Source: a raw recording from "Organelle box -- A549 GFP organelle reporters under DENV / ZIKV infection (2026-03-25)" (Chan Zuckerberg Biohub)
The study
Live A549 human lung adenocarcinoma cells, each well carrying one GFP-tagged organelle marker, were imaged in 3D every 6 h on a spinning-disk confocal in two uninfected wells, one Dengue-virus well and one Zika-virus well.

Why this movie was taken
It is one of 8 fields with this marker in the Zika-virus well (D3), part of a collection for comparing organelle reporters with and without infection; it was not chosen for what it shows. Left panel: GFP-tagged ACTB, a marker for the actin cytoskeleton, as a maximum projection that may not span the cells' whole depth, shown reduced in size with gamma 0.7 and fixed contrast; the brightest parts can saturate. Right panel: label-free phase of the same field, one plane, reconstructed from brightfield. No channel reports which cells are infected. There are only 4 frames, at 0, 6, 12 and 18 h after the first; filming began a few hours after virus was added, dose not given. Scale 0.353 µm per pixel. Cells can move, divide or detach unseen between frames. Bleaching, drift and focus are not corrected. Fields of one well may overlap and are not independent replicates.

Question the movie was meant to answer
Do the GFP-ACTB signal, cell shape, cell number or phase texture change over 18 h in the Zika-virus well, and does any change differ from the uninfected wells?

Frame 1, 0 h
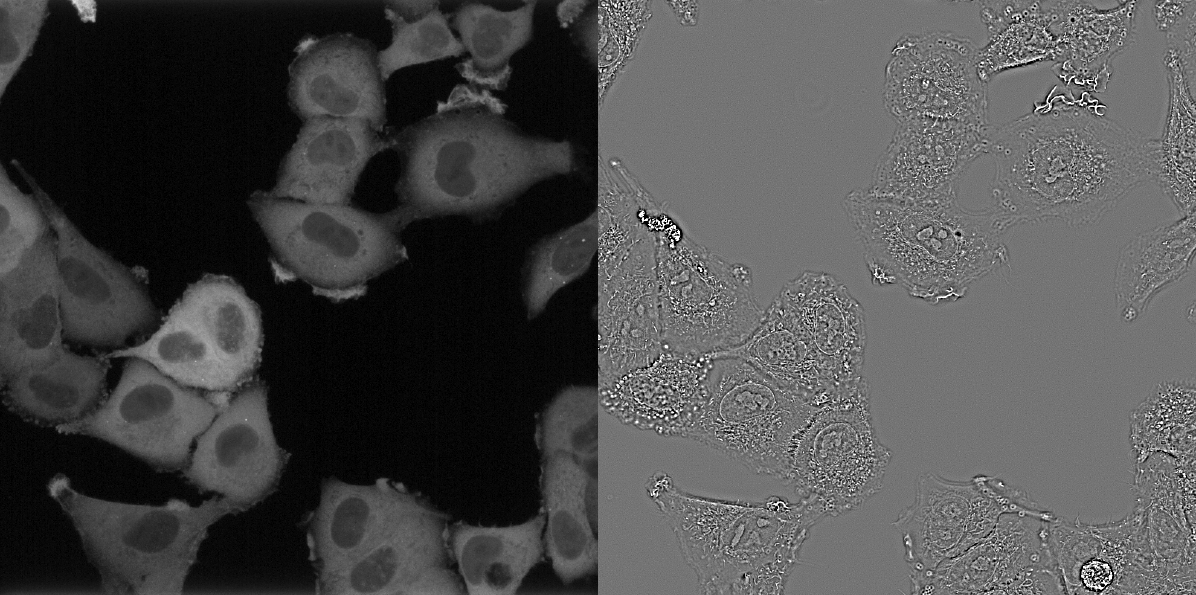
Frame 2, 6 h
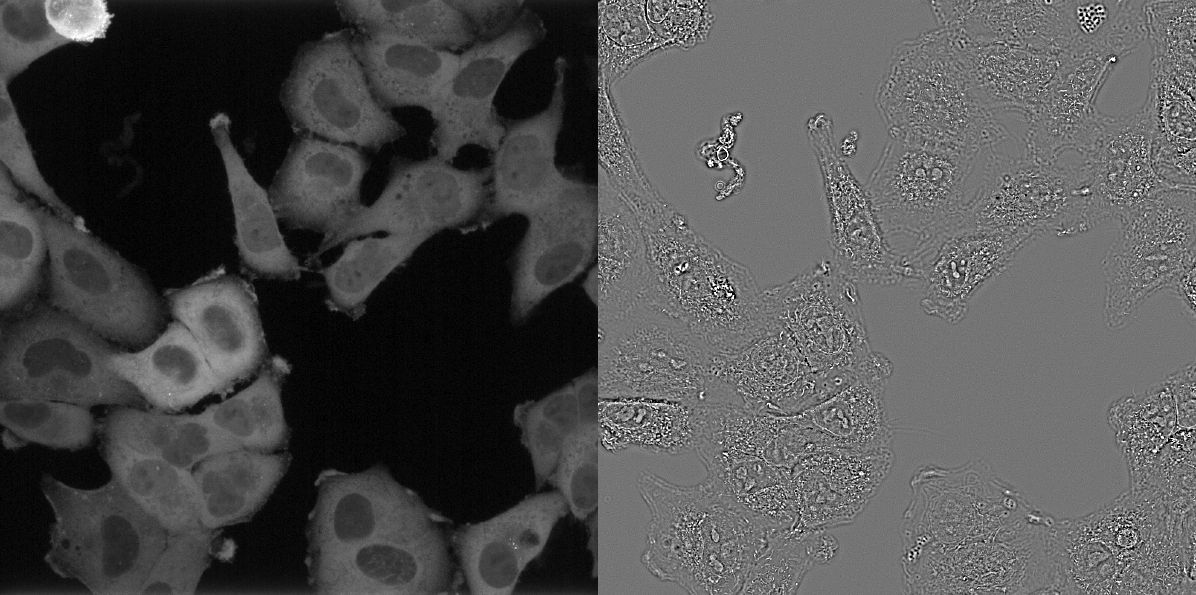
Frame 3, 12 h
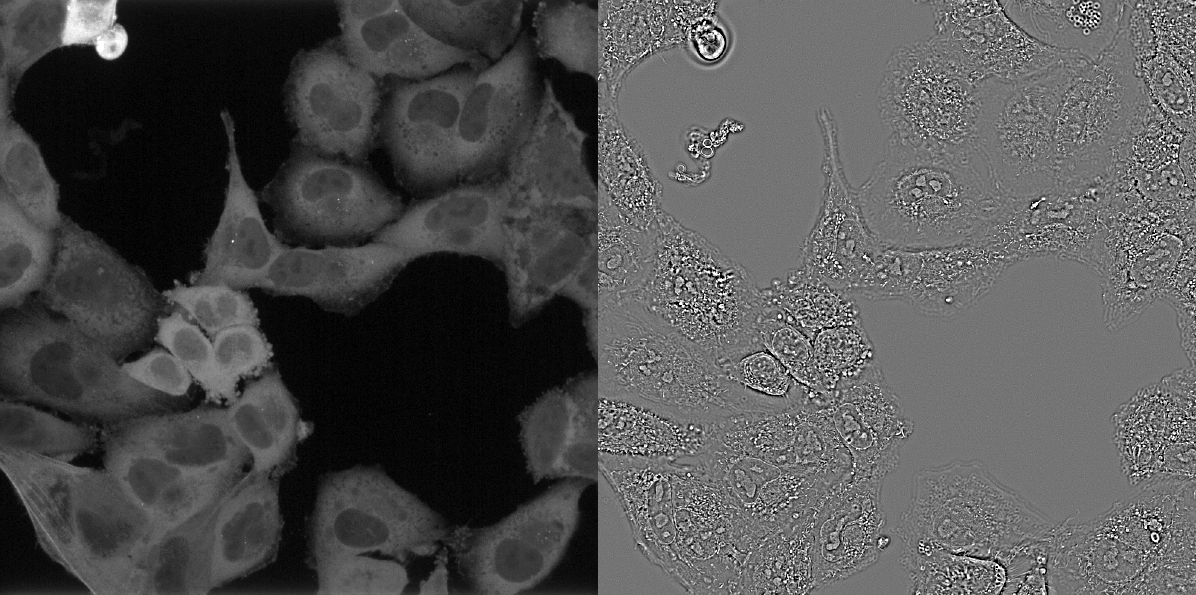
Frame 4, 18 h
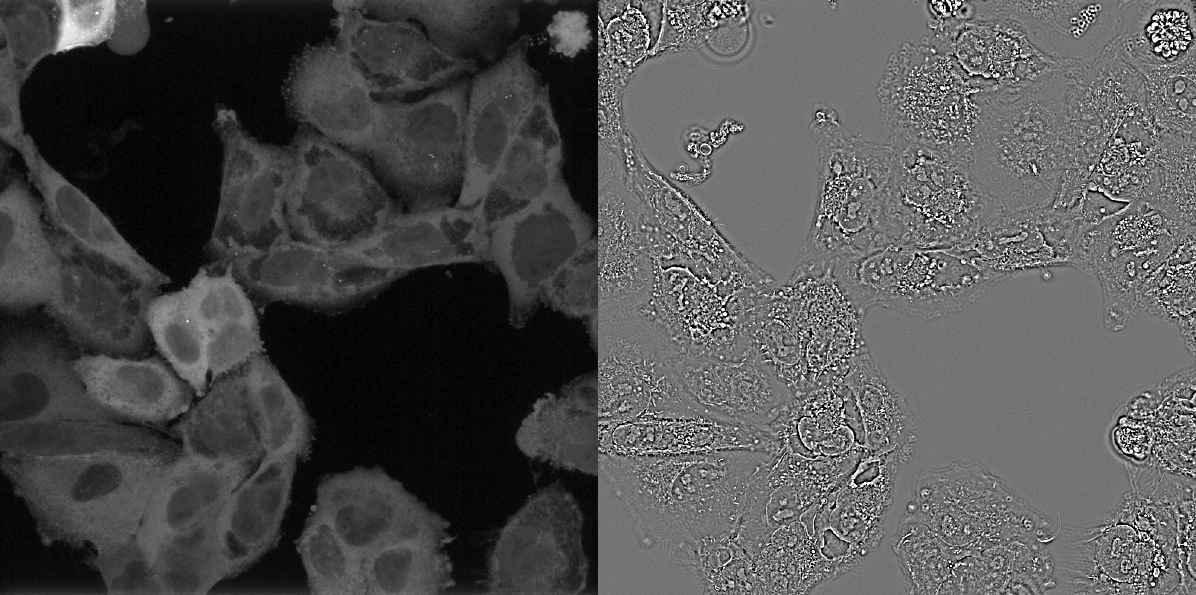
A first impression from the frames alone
A nucleus loses its contrast in GFP-ACTB without visible division, as the cytoplasm becomes mottled. Seen: a nucleus here is clearly darker than cytoplasm at 0 and 6 h, barely distinguishable at 12 h when mottling begins, and still pale at 18 h inside a scalloped actin-poor surround. One large nucleus remains visible and no daughter pair is apparent. Inference: the notes explain pale nuclei by actin trapped at mitotic exit, which does not easily fit this cell. Actin may enter a non-dividing nucleus (stress-driven import, reduced export or a leaky envelope), or the cytoplasmic signal around it may have fallen or thinned. If it precedes the zones, it could be an early sign of cell change.

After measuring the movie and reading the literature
Nucleus blends in as its cytoplasm dims
In one cell of the Zika-virus well the nucleus seems to fill with fluorescent actin, but after 6 h its brightness stays about the same while the surrounding cytoplasm dims and dark patches appear; the cause of the dimming was not tested.

What cannot be tested comes first: these are projections of unstated depth, with no infection or ER marker, so neither true actin concentration nor cause can be shown.

The sight is partly confirmed. One cell keeps one large nucleus over 18 h with no daughters seen. Its N/C ratio reaches 0.93 (0.88-0.98 under ROI jitter) at 18 h, from 0.73 (0.67-0.85) at 6 h; at 12 h it is 0.77 (0.74-0.86), not separable from 6 h.

The reader offered two causes: actin entering the nucleus, or cytoplasmic signal falling. The second fits better. After 6 h nuclear signal is 100, 100, 100 while the ring falls 152, 127, 106. In 6 of 6 tracked Zika-well zone cells, cytoplasm falls from 12 to 18 h and the nucleus changes by -15% to +11%. These cells were chosen for their zones, share one well, and one has uncertain identity.

Several measurements cut the other way. The target nucleus brightened about 11% between 0 and 6 h, roughly 30% of the whole log change in N/C. Nuclei of 3 of 3 zone-free or uninfected tracked cells dimmed instead. Zone-cell nuclei at 18 h are slightly brighter than uninfected ones, with overlap. Zika-field nuclei picked as zone-free also have a raised median N/C, 0.77, between 0.94 for zone cells and 0.60 for uninfected, so paling is not clearly tied to zones; that sample and its fixed ring are rough. A vacuolated Dengue-well cell showed no cytoplasmic fall.

Could the projection make this? Partly. The cell's area grew 22% between 6 and 12 h, so spreading can explain dimming there, and masked total signal fell 24% from 12 to 18 h. Brighter cytosol fell too, 185 to 152. Flattening alone does not draw scalloped patches. Bleaching and display scaling are unlikely, since zone-free cells keep dark nuclei.

ER displacing cytosol is inferred. The nearest paper opened, PMC10754076, shows Zika gathering ER beside the nucleus; PMC8435300 shows bloated ER factories. What is left as new is only how this looks in an actin reporter. A small true loss of nuclear exclusion stays open. No 'early sign' is shown: at 12 h the cytoplasm is already mottled. No paper comes with the record, and searches found none reporting this readout.

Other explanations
1. Net actin entry or reduced export as main cause: about 12%. For: +11% at 0-6 h; nucleus/p90 cytosol 0.54 to 0.66 from 6 to 18 h in the target. Against: no absolute rise after 6 h; a second tracked cell starts already high (nucleus/p90 0.72 at 6 h, 0.69 at 18 h), so no consistent rise. 2. Spreading, thinning or partial-depth projection: contributor about 45%. For: area up 22% from 6 to 12 h, p90 cytosol falling 185 to 152. Against as the whole cause: scalloped patches, and area returns by 18 h. 3. Loss of GFP-ACTB from the cell with nucleus spared: contributor about 20%; masked total falls 24% from 12 to 18 h, not separable from projection loss. 4. Unseen division or replacement: under 5%. 5. Bleaching or display scaling: under 3%; zone-free cells keep dark nuclei. Contributors are not exclusive.

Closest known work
Nearest, opened in passages: PMC10754076, live super-resolution of ER in ZIKV-infected cells; ER clusters grow, merge and gather beside the nucleus (50-300 um2) with viral proteins and dsRNA. Same: perinuclear remodelling. Differs: ER reporter; nuclear contrast not discussed in the passages read. Left as new: only the appearance in a GFP-actin reporter, i.e. a nucleus that blends in. PMC8435300 (opened passages): EM of ZIKV glioblastoma; deranged ER factories, some with bloated vacuole-like ER; its abstract says cytosol outside factories resembles uninfected cytosol, which does not predict the general fall in brighter cytosol seen here. PMC13288479 (opened passages): replication vesicles in WNV/ZIKV-infected A549 cluster at one side of the nucleus by about 24 h; same cell line, different readout. PMC10766649 (opened passages): ZIKV moves F-actin, tubulin and vimentin toward the nucleus; opposite sign to actin-poor zones. PMC9555206 (not opened, abstract): ZIKV vacuoles in neural progenitors. PMC6694222 (not opened, abstract): exportin-6 and nuclear actin, no flavivirus.

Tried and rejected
Nuclear rise: none after 6 h, but +11% at 0-6 h. Ring and whole-cell masks agree on direction. ROI jitter: 18 h robust, 12 h not. Bleaching/scaling: zone-free cells keep or gain contrast. Division: none seen. Zone specificity at 18 h: weakened. N/C medians are 0.94 in 8 zone cells, 0.77 (0.36-1.12) at 25 nuclear sites in ZIKV fields picked as zone-free, 0.60 (0.47-0.83) in 11 uninfected. That 25 is flawed: on the overlay a few ROIs miss the nucleus and a few cells carry small zones. The fixed ring also overlaps large or second nuclei, pushing N/C toward 1, so these medians are rough. DENV vacuolated cell: cytoplasm 119 to 117, nucleus 89 to 94, no fall. Not testable: z-resolved concentration, infection, ER.

